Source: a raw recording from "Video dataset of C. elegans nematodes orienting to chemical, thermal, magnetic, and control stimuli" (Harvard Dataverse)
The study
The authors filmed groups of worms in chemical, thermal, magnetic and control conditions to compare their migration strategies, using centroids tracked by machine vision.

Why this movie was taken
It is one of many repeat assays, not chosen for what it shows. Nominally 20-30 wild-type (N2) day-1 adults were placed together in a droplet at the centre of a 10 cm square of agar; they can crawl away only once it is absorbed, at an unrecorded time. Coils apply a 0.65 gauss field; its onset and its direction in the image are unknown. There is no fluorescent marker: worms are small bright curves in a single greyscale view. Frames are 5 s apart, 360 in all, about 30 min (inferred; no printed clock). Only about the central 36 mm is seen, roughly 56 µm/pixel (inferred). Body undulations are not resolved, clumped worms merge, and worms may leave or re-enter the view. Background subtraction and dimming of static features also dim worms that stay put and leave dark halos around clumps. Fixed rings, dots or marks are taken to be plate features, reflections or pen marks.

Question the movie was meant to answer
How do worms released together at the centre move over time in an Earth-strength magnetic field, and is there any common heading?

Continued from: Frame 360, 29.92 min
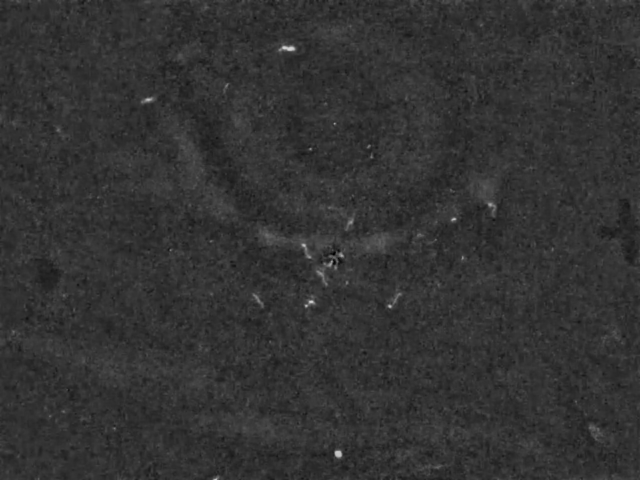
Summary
Adult worms crawl by passing body bends against a thin water film, exploring in runs broken by turns. At 0.00 min most were probably held in a compact clump at the release point. Bodies kept bending within it but rarely got clear, probably because residual liquid and entanglement held them there. The few worms already outside crawled at full pace from the first minute, about 0.25 mm/s in one case, and some turned back into the clump. The clump began loosening around 7.5 min, and separations became more frequent by 11.25 min. Dispersal was sustained by 15.00 min, with six or seven bodies free after a peak of nine near 14.2 min, and about twelve were separate at 20.84 min. Release was uneven: the clump repeatedly opened and drew in while some worms probably returned.

Free worms commonly covered 0.1-0.2 mm/s throughout, with runs near 0.25. Their runs diverged, crossed and turned back, while some animals were lost at the edges. By 28-30 min the core was sparse, perhaps nearly empty, and worms still moved in and out of the release area. Confinement had given way to scatter with frequent returns.

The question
The movie answers the question partly. It clearly shows how the group moves: a long, staggered release, then runs and turns in many directions (15.00, 22.50 and 29.92 min). No lasting common heading is evident. Headings of free worms over 5 s steps nearly cancel when pooled, leaving a mean vector of about 0.04 of its maximum, whereas one shared heading in a fifth of the steps would give about 0.2. Worms gathered beyond the ring by 25.6 min were already separating at 25.84 min, and the strongest lean, seven of ten bodies on one flank at 27.50 min, was gone by 29.09 min. One sham-current and one field-cancelled repeat, with fewer free worms, gave larger leans (about 0.2), so uneven headings arise without an applied field. A weak bias, or different preferred headings in individuals, cannot be excluded: field direction and onset are unknown, identities are lost, and two control repeats are too few.

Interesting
1. Release, not crawling, set the pace of dispersal. Free worms moved at a median near 0.18 mm/s both in the first minutes and after 15 min, while most of the group stayed confined. The hold is therefore local to the clump, as residual liquid or entanglement would be. A sham-current repeat kept its clump for the whole 30 min and a field-cancelled one emptied by about 15 min, so timing varies without an applied field. Confidence is high for the speeds, low for the cause. Test by varying droplet volume and by spacing worms before release.

2. Worms often turned back toward the release point; six of about nine lay within 5 mm of it at 29.92 min. Local search after food removal could contribute, but it usually lasts about 15 min (PMC4358340), so a residual odour, late release or loss of distant worms at the edges are also possible. Confidence is high for the turning, low for its cause. Compare tracks with random-walk simulations, vary time off food, and release worms away from a conditioned spot.

3. Free worms met and parted quickly, within 10 s near 23.84 min, suggesting little lasting attraction. N2 is known to be solitary on food through high NPR-1 activity, but its role here is a guess. Confidence is low to moderate. Compare contact durations with *npr-1* mutants at matched densities.

